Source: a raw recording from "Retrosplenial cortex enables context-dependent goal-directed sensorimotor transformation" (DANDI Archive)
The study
The authors ask how context changes the flow of cortical activity from sensation to movement. Thirsty head-fixed mice lick for water within 1 s of a brief whisker deflection, rewarded in only one of two alternating background noises; licking after a tone is always rewarded.

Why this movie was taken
It is one of many sessions, here a control. Awake mouse PB197 probably carries tdTomato (inferred), which does not sense calcium, and probably no ChR2; genotype is unconfirmed. Brightness changes can reflect blood, movement or stray light. One panel shows widefield dF/F of left dorsal cortex through the skull: anterior right, lateral up, midline along the bottom; the top right corner is outside the brain. Single cells are not resolved. Pixels are 27.8 µm, enlarged 2x. Four 5 s trials in pink noise (whisker rewarded) are joined, so the picture jumps at 5, 10 and 15 s. Whisker deflection at 1.0 s (first lick about 1.9 s, water) and 6.0 s (no lick response); no-stimulus trials at 11.0 and 16.0 s (no lick response). Blue laser for 1 s from each of these times: first at x 27%, y 17%, then at a control site just off the left edge. Frames are 0.1 s apart, each averaging 5 raw frames, lightly smoothed, baseline-subtracted per pixel, without haemodynamic, motion or bleaching correction; black is -4.3%, white +3.0%.

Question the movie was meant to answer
Without a calcium signal, what brightness changes appear around the whisker stimulus, laser and licking, where and when?

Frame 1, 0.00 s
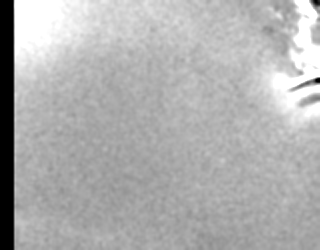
The left dorsal cortex of an awake, thirsty mouse is being watched through the skull, from posterior visual and whisker territory to frontal motor areas. Normally a deflected whisker drives brainstem, then thalamus, then whisker somatosensory cortex, whose output reaches secondary somatosensory and motor areas and can end in licking. Pink noise here means that licking to the whisker pays.

In this control, the cells probably carry tdTomato, whose fluorescence does not follow calcium, so spikes should not brighten them directly. Active cortex can still change the signal indirectly: arterioles dilate, blood volume rises, and haemoglobin absorbs more light, typically over a second or so. Licking can also shift the brain and its blood. The trials ask what such effects, plus the laser, look like without a calcium report; without ChR2, the laser should not recruit inhibitory neurons.

One second before the whisker deflection, most of the cortex sits near baseline, with an almost even signal and no focus in presumed whisker cortex. The posterior-lateral corner and anterior edge are already saturated bright. Because they precede stimulus and laser, they are not evoked; the sharp light-and-dark bands anteriorly suggest shifted edges or stray light, probably from movement, rather than neural activity.

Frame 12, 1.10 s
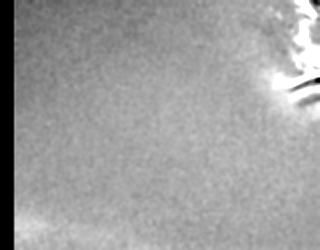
The whisker deflection and laser have just begun, and presumed whisker cortex shows no focal response. Thalamic input normally reaches barrel cortex within tens of milliseconds, so a calcium reporter would probably be brightening by now. The flat signal is what tdTomato should give even if neurons are firing, and it says nothing about whether they are. Blood volume would barely have begun to rise. The laser site does not stand out either.

The large change came before the stimulus: the posterior-lateral cortex lost its saturated signal between 0.4 and 0.6 s, fell below baseline by 0.9 s, and remains dim. A dilating vessel bed would darken tissue, but a drop of several percent this fast, strongest at the edge, better fits spontaneous movement or changing stray light; a slower blood contribution is possible. The anterior glow swells and shrinks on its own schedule, also unlinked to the stimulus. Any later response must therefore be judged against a baseline that is already shifting.

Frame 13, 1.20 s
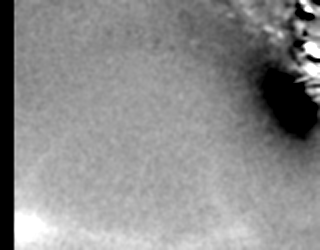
The frontal edge of cortex abruptly loses signal, probably because the mouse moved rather than because neurons there fell silent. About 0.2 s after whisker deflection, the anterolateral margin flips from above baseline to below -4.3% in one 0.1 s step, with a dark halo reaching back into frontal cortex. The posterior-medial corner brightens to saturation at the same time, and the medial edge brightens more weakly.

Dilating arterioles would be too slow to do this. A small brain shift or changed stray light fits the speed, the opposite signs at the two ends and the rearranged anterior bands. Movement could also quickly displace blood in large veins near the midline, but that is a guess. The whisker may have startled the mouse or begun face movements, well before the first lick at 1.9 s; one trial cannot separate this from the earlier anterior swings.

Presumed whisker cortex and the laser site still show no focus. With a calcium reporter, this frontal loss could be mistaken for suppression of motor cortex.

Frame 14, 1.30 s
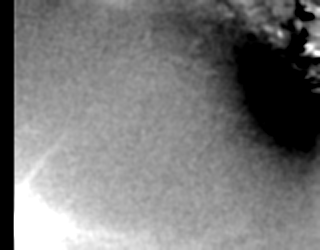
The mouse is probably still moving or straining, so the front-to-back imbalance grows rather than springing back. The frontal loss extends backward and laterally along the anterolateral margin, while the posterior-medial gain spreads into a much larger saturated patch. Two opposite changes growing together over 0.2 s fit a continuing tilt, shift or change in stray light better than a single jolt. Motor cortex falling silent would not dim tdTomato like this.

A thin bright line now runs anterolaterally from the posterior patch. It is probably a surface vein draining toward the midline, because the same line branches like a vessel in another session from this mouse. A vein holding less blood would absorb less light, and large draining veins do lose haemoglobin early when mice start to run (PMC11931294), but a displaced vessel edge would look similar in so brief a view.

Presumed whisker cortex and the laser site still lack a focal response. The first lick is 0.6 s away, so tongue contact with the spout cannot explain this, though earlier face or jaw movement could.

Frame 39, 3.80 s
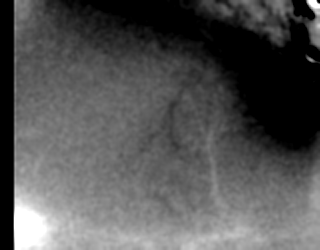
A slower, probably blood-related change now emerges beneath the movement: an artery on central-frontal cortex seems to dilate while a nearby vein pales. The dark branching line appears from about 2.8 s and deepens smoothly to 3.8 s, ignoring 0.1 s jumps of up to 0.8% in surrounding cortex. It darkens along its centre without a bright flank, as a widening artery should and a shifted edge should not. A separate bright line, draining toward the midline, brightens first at 2.1 to 2.5 s, fades by 3.0 s and returns by 3.4 s; a vein carrying less, or more oxygenated, blood would do this. In running mice, draining veins lose haemoglobin before arteries gain it, and the arterial gain peaks about 3 s after onset (PMC11931294).

Medial cortex brightens around the first lick, then the cortex falls from near baseline at 2.1 s to about 2% below by 3.4 s. One trial cannot separate lick, water and laser offset, but three other lick trials from this mouse, with whisker or tone, show a similar slow fall.

The anterolateral loss spreads along the lateral margin by about 1.5 s and persists, so a brief startle alone cannot explain it. Presumed whisker cortex shows no distinct focus. In a calcium recording, this late dimming could pass for suppression after licking.

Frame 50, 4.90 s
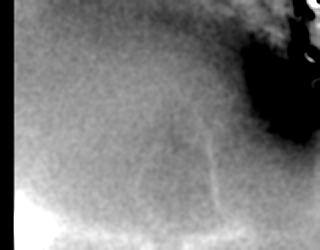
The artery on central-frontal cortex is probably relaxing toward its resting diameter: its dark branching line loses about half its contrast in a second, smoothly. Most of the broader recovery is not its doing. The cortex climbs from about 1.7% to 0.4% below baseline, but roughly 1% of that arrives in 0.2 s, between 4.4 and 4.6 s, as the anterolateral loss retreats. That is too fast for vessel diameter and fits movement or a changed light path, with only a slower remainder left for falling blood volume.

The anterolateral loss also shrinks and spreads again by 4.4 s before that retreat. Continued licking or jaw movement may drive this, but later licks are not given. The frontal deficit and an enlarged posterior-medial gain remain.

The bright line draining toward the midline keeps its contrast through these jumps, with a fainter one behind it. That favours veins carrying less, or better oxygenated, blood over momentary displacement, although a sustained shift remains possible. In a calcium recording, this recovery could pass for cortex reactivating.

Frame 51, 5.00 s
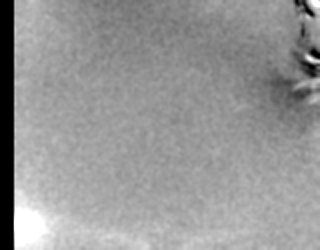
The cortex has not recovered in 0.1 s: this is a new trial, again one second before a whisker deflection. The frontal loss, the bright line from the midline and the last trace of the dark branching vessel vanish at the join, so their disappearance says nothing about vessel diameter or neural activity. If the baseline is taken afresh for each trial, subtraction itself would also hide any lasting change in blood volume or posture.

Most of the cortex now sits near baseline, and presumed whisker cortex has no focus. Yet the posterior-medial corner is already saturated and the frontal edge carries a mild dimming and light-dark bands, with neither whisker nor laser to cause them. Movement or stray light probably explains these; blood in the posterior veins could add to the corner.

This trial ends without a lick response and its laser falls outside the view, so it offers a useful comparison: slow dimming tied to licking or reward should be weaker here.

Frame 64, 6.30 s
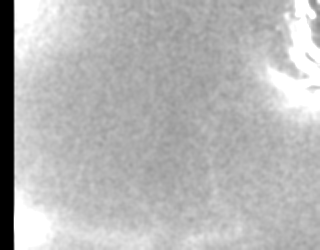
The mouse probably moves again around the whisker deflection, although no lick response follows. The anterior bands are already losing their dark parts at 5.9 s and turn saturated at 6.0 s, in the frame where whisker and laser begin; the gain then reaches back into frontal cortex at 6.3 s. The first trial dimmed here about 0.2 s after its deflection, so neither sign nor timing is fixed by the whisker input, as a shift or facial movement in a different direction might explain. Stray laser light could add to the onset, but a steady beam would not explain the later spread.

At 6.0 s the medial cortex also brightens, the posterior-medial patch enlarges and the line draining toward the midline stands out, then all weaken within about 0.2 s. Veins briefly carrying less blood, or a small shift, could do this.

Most of cortex had brightened slowly, by about 1% from 5.0 to 5.9 s, before the stimulus. Falling blood volume could produce that rise, as could drifting posture or light. The posterior-lateral corner was already climbing, so its saturation is not clearly laser-driven.

Presumed whisker cortex still has no focus. With a calcium reporter, this frontal gain could pass for motor cortex activation.

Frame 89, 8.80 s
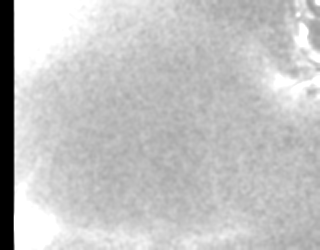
Without a lick, the cortex shows none of the first trial's late fall, which supports tying that dimming to licking, reward or accompanying movement rather than to the whisker deflection. Most of the cortex slips to about 0.6% above baseline by 7.0 s, then climbs to about 1.4% by 8.7 s, the level it already had at stimulus onset; at that delay the first trial lay about 2% below baseline. The central-frontal artery does not darken. Slowly constricting arterioles, perhaps as arousal wanes, would let more light escape like this. However, the gain is strongest in the posterior-lateral corner, where saturation spreads inward, so drifting posture or stray light probably contributes. Another session from this mouse agrees: its no-lick whisker trial also lacked the fall that its three lick trials had.

The frontal gain collapses by 6.7 s while the laser is still on, dips further at 7.0 s and returns by about 8.2 s with it off, so steady laser light cannot explain it; renewed face or body movement could. Presumed whisker cortex still shows no focus. With a calcium reporter, this slow climb could pass for widespread activation.

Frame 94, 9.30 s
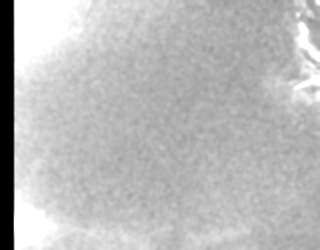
The frontal cortex loses its extra brightness over about half a second, probably as the mouse's face or body settles, not because motor neurons fall quiet. The glow retreats step by step toward the anterior edge, more gradually than the earlier single-frame flips. Meanwhile the bright bands at that edge rearrange and sharpen, which fits shifting tissue or stray light. The laser has been off for over two seconds, so neither it nor the whisker deflection directly drives this.

The slow climb across the rest of cortex has ended: most of it eases from about 1.3% to 1.0% above baseline. Blood volume may have stopped falling, but the still-saturated posterior-lateral corner keeps drifting posture or light as an alternative.

The artery that darkened after the first trial's lick shows no change here, and neither does the vein beside it, so this small decline need not involve vessel diameter. Presumed whisker cortex still has no focus.

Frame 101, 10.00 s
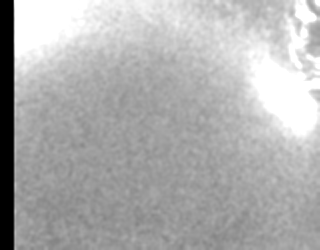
The mouse was probably still moving as the no-lick trial ended: the frontal edge dropped below baseline at 9.4 s, almost recovered by 9.5 s, then flared and shrank between 9.8 and 9.9 s. Most of the cortex jumped up by about half a percent with that flare, in the same 0.1 s. Reversals this quick are too fast for arterioles, and tdTomato would not report spikes. This corrects my suggestion that the face or body was settling.

The current frame starts a new trial, so the large frontal gain and the loss of the posterior-medial and midline gain cannot be read as responses across the join. The frontal gain nevertheless matters: it saturates frontal cortex with no whisker deflection scheduled and one second before the laser, so neither is needed to produce it. Spontaneous face or body movement, or stray light, probably is enough. Most other cortex lies near baseline, without a focus in presumed whisker cortex, while the posterior-lateral corner is again saturated.

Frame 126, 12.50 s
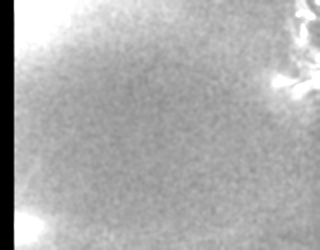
The mouse probably moves several times in this trial, although no whisker was deflected and no lick response is recorded. The frontal gain shrinks from 10.2 to 10.8 s, roughly doubles in area at 11.0 s as the laser begins, falls back within 0.2 s and is small by 11.7 s. The flare was growing slightly by 10.9 s, so the laser did not clearly start it. At 12.1 s, just after the laser ends, frontal cortex flares again, and the posterior-medial corner goes from dim to saturated in 0.2 s. By 12.5 s the frontal flare has mostly collapsed while the posterior-medial gain stays. The two ends brightening together do not fit a simple tilt; a more complex shift or altered light path does. The laser's offset could coincide with or startle the mouse, but losing stray light should not brighten cortex.

Most of cortex, especially medially, dims by nearly 1% from 10.8 to 11.9 s, and a faint dark line follows the vein that brightened in the first trial. Veins filling with blood may contribute to this slow dimming, but the rebound of about 0.7% in 0.1 s at 12.1 s favours movement. Presumed whisker cortex shows no focus.

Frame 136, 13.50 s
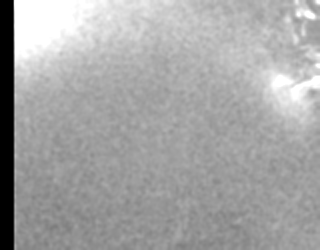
The mouse probably shifts again around 13.3 s, ending the posterior-medial gain that began near 12.1 s. That corner stays saturated through 13.2 s, varying a little in size, then shrinks at 13.3 s and is gone by 13.4 s. The loss is not confined to it: medial cortex as a whole drops by about 0.8% in the same 0.1 s, whereas presumed whisker cortex changes by only about 0.2%. The frontal glow reaches slightly farther back at the same time. Opposite changes at the two ends fit a brain shift or altered light path. Midline veins refilling as the animal relaxes could add to the medial loss, but that is a guess; arterioles would rarely dilate this quickly.

The laser has been off for over a second and there was no whisker deflection or lick response, so none of these directly drives the drop. Presumed whisker cortex has no focus, and no dark branching vessel appears. The posterior-lateral corner stays saturated, so it varies separately from the posterior-medial one. With a calcium reporter, this loss could pass for visual or retrosplenial suppression.

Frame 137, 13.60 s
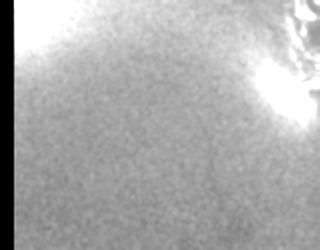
The mouse probably makes a quick face or jaw movement, or strains briefly, because the frontal edge of cortex flares from a small glow to a large saturated patch in one 0.1 s step. The separate bright bands there merge and the gain reaches back into frontal cortex. Arterioles cannot constrict this fast, and tdTomato would not report a burst of motor cortex spikes.

No whisker was deflected and the laser ended 1.6 s ago, so neither is needed for a frontal gain at least as large as the one after the whisker deflection in the second trial. The trial is scored as having no lick response, but that may not exclude a later lick.

The posterior-medial cortex stays near baseline, having lost its gain about 0.2 s earlier, so front and back need not move together; a local shift or light change at the anterior edge fits better here. A very faint dark line lies on the vein that brightened after the first trial's lick, not on the branching artery, and one frame cannot say whether it holds more blood. Presumed whisker cortex still has no focus.

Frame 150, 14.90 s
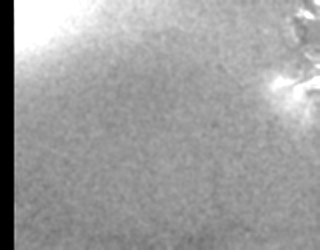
The mouse probably holds a face or body movement for about 0.6 s and then gradually releases it. The frontal gain is largest near 13.7 to 13.8 s, stays broad through 14.2 s, then retreats toward the anterior edge by 14.9 s, where separate bands reappear. No whisker, laser or recorded lick response accounts for this.

The vein draining toward the midline, the one that brightened after the first trial's lick, now darkens instead. It is already slightly dark by 14.1 s, deepest from 14.5 to 14.7 s and fading by 14.9 s, with a fainter parallel vein behind it doing the same. More blood, or less oxygenated blood, in these veins would explain it, and medial cortex dims with them. A thin light fringe on one flank at 13.9 and 14.2 s shows that a small sideways shift, roughly a tenth of a millimetre or less, adds to the picture, but the later dark line has no such fringe. The branching artery nearby does not darken, so this episode is a venous change without the arterial one.

Much of the cortex dims by about 0.7% from 14.2 to 14.6 s, perhaps with a blood contribution. Presumed whisker cortex shows no focus.

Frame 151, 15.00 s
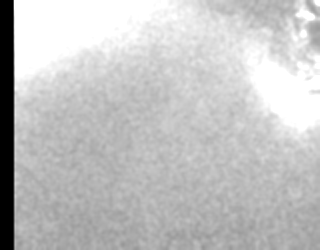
The mouse has not driven this jump within 0.1 s: a new no-stimulus trial begins here, with its laser, again outside the view, due at 16.0 s. What counts is the starting state. Nearly the whole cortex sits about 1.3% above baseline, more so laterally than near the midline, whereas the earlier trials began roughly 0.2 to 0.8% above it. Blood volume may be low at this moment, with arterioles relatively constricted, so haemoglobin absorbs less light. Posture or stray light could do the same, and a fixed lamp or bleaching transient should have recurred at every trial start.

The frontal cortex and the posterior-lateral corner are both heavily saturated, the frontal patch following the anterolateral margin. Spontaneous face or body movement is probably enough, since no whisker or laser preceded it in this trial. Presumed whisker cortex has no focus. From this raised start, a later fall could be mere return to baseline, which a calcium recording might present as suppression by the laser.

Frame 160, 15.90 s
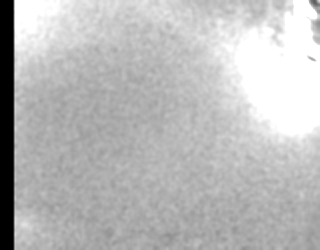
The mouse probably makes another sudden face or body movement just before the laser, with no whisker deflection to prompt it. The frontal gain barely changes until 15.6 s, then at 15.7 s it more than doubles in area, spreading back and laterally along the anterolateral margin as the anterior bands merge. The posterior-medial corner brightens by about 2% in the same 0.1 s. By 15.9 s, the posterior-lateral saturation has shrunk abruptly and lateral cortex, including presumed whisker cortex, has lost about half of its excess. Arterioles are too slow for these steps, and tdTomato should not report spikes.

Frontal and posterior-medial cortex again brighten together, as near 12.1 s, so the simple front-to-back tilt I favoured cannot explain every episode; a more complex shift or changed light path fits better.

Much of cortex remains above baseline, but its lateral part is already falling fast before the laser at 16.0 s. In a calcium recording, continued decline could be mistaken for laser suppression. Presumed whisker cortex has no focus.

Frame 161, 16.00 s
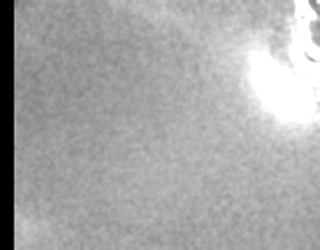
The mouse is probably completing the movement that began at 15.7 s, and the laser, due now, happens to coincide with it. In 0.1 s the posterior-lateral cortex loses what remained of its saturated patch and drops to about baseline. Neighbouring lateral cortex, including presumed whisker cortex, continues a fall already under way, from about 0.6% to 0.2% above baseline, while medial cortex hardly changes. The frontal gain shrinks toward the anterior edge and its bands separate again, but the weak posterior-medial gain persists.

Stray laser light should add signal, and without ChR2 the laser should not recruit inhibitory neurons. Nor would tdTomato report silenced spikes, and arterioles cannot dilate this fast. The same corner also collapsed before any laser in the first trial, so a brain shift or changed light path is likelier.

The largest step falls at laser onset only in the posterior-lateral corner; in presumed whisker cortex the larger step, about 0.5%, came 0.1 s earlier, before the laser. In a calcium recording, this return toward baseline could still convincingly mimic laser suppression of whisker cortex.

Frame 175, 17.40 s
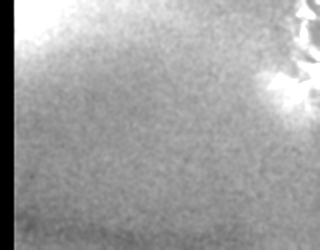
The mouse probably rolls or changes posture again just as the laser ends, because posterior-lateral cortex goes from about 1% below baseline at 16.9 s to saturated by 17.2 s, with the gain running along the lateral margin. Arterioles could hardly constrict so much so fast. The posterior-medial cortex brightens to about 2.7% by 16.5 s, fades by 16.9 s, brightens again with the lateral gain at 17.1 s, and then drops by about 4% in 0.2 s to below baseline. Medial cortex and a strip beside the midline fall with it by about 1.5%. A mediolateral shift or redirected light fits these steps, though refilling veins may deepen the midline dimming.

The posterior-lateral deficit nearly matches the laser window, which makes it look laser-evoked. However, the same corner was saturated during the second and third trials' lasers at the same site, so chance movement or a reaction to the light is likelier than a fixed optical effect; one trial cannot decide. The frontal gain shrank by 16.5 s, then held fairly steady apart from a brief swelling at 17.1 s.

Presumed whisker cortex shows no separate focus, only the edge of this gradient. A calcium recording could present this as laser suppression followed by rebound.

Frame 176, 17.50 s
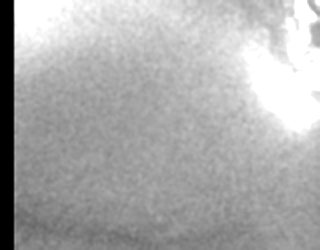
The mouse probably makes another quick face or jaw movement, or strains briefly, because the frontal gain expands in a single 0.1 s step. A patchy glow at the anterior edge becomes one saturated area running back and laterally along the anterolateral margin, and the separate bands merge. Neighbouring lateral frontal cortex brightens slightly. Arterioles cannot constrict this fast, and tdTomato should not report a burst of motor cortex spikes.

The laser went off about 0.5 s ago and no whisker was deflected, so neither directly drives the step. It closely resembles the flare at 13.6 s, also in a no-stimulus trial, which suggests a recurring spontaneous movement.

The posterior-lateral gain shrinks only slightly and the dim strip beside the midline persists. This favours a local change at the anterior edge over a whole-brain tilt. The strip's independence from the flare leaves room for slowly refilling veins there, but does not prove it. Presumed whisker cortex still has no focus.

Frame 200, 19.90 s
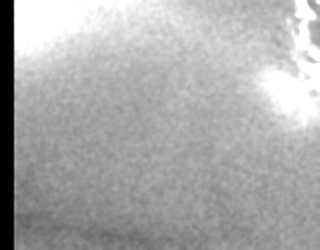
The mouse probably relaxes and then moves or strains once more, well after the laser and with no whisker deflection. The frontal gain stays broad at 17.9 s, shrinks by 18.7 s, flares again by 19.1 s and retreats by 19.9 s.

The strip beside the midline lightens to about baseline by 17.9 s, but so does the medial cortex next to it, so the strip stays roughly 0.4 to 0.6% darker than its neighbour. It darkens again at 18.8 to 18.9 s, before the flare, and deepens with it at 19.1 s, most strongly posteriorly; by 19.9 s it has only partly lightened. A long dark band with changing depth suits blood in the sagittal sinus, whose haemoglobin absorbs light. Straining could raise venous pressure and fill it, but part of the darkening comes before the flare, and a shift of the vessel's edge would look similar. Most cortex brightens slightly to 18.7 s and dims by 19.1 s, while the posterior-lateral gain ends larger.

Presumed whisker cortex shows no focus, as throughout. Across these four trials, large fast changes recur without whisker, laser or licking, so in a calcium recording single-trial timing alone could not identify neural responses.

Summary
Normally a whisker deflection drives brainstem, thalamus and whisker cortex, then secondary somatosensory and motor areas, and can end in licking. Here the cells probably carry tdTomato, so spikes are not reported. What remains is mostly brain movement and redirected light, with a slower vascular response visible after the lick.

In trial one, frontal cortex lost signal at 1.2 s as posterior-medial cortex gained. After the first lick, much of cortex fell to about 2% below baseline by 3.4 s. A vein draining to the midline brightened from 2.1 s, and a branching artery darkened smoothly from 2.8 to 3.9 s, then half recovered by 4.9 s; the wider recovery came mostly in one quick step at 4.4 to 4.6 s. In trial two, without a lick response, frontal bands flipped bright at 6.0 s, and the cortex stayed about 0.5 to 1.5% above baseline with no arterial darkening. Without any whisker stimulus, frontal flares recurred at 11.0, 12.1, 13.6, 15.7, 17.5 and 19.1 s, and posterior-lateral cortex dropped at 15.9 to 16.0 s and recovered by 17.2 s. Presumed whisker cortex never showed a distinct focus.

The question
The movie answers this partly. Around the whisker stimulus, frontal cortex changed within 0.3 s, but with opposite signs (1.2 and 6.0 to 6.3 s), and bright flares needed no stimulus. No whisker focus appeared, as in earlier tdTomato controls (PMC8285666). The laser produced no focus at its in-view site (1.0 to 2.0 s; under about 0.2% locally, against 2 to 3% under the laser in a calcium-reporter recording). The posterior-lateral loss during the fourth laser was absent in the second and third trials at the same site. After licking, broad dimming followed, absent in the other whisker trial. Another session from this mouse repeats this: three lick trials, with whisker or tone, each show early frontal loss, posterior-medial gain and slow dimming, while its no-lick whisker trial shows none. Licking is not strictly required, because a whisker trial scored without a lick response in a third session gave a similar sequence. So the main places and times are known, and movement around licking is the likeliest driver, but causes are not proven: laser and whisker onsets coincide, the edges saturate, and genotype is unconfirmed.

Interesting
1. The branching vessel that darkened after the lick is probably a dilating surface artery: its contrast grew over about 1.5 s along its centre, ignored fast jumps, and similar darkening followed the lick trials of another session. Confidence is moderate. Green reflectance imaging with vessel-width measurement, averaged over lick and no-lick trials, would test it.

2. The bright line is probably a draining vein that paled before the artery darkened, then darkened at 11.9 and 14.5 s while the artery stayed unchanged. Running mice show early venous loss of haemoglobin before the arterial gain (PMC11931294). Confidence is moderate that it is a vein, low on whether volume, oxygenation or a small shift changed. Two-wavelength reflectance would separate these.

3. The strip beside the midline stayed dark after 17.2 s, deepening at 18.8 s and again with the frontal flare at 19.1 s. Straining might fill the sagittal sinus, but the first step precedes the flare and a shifted vessel edge would look alike. Confidence is low. Face video and chest-movement recording, alongside sinus width from registered images, would show whether filling follows effort.

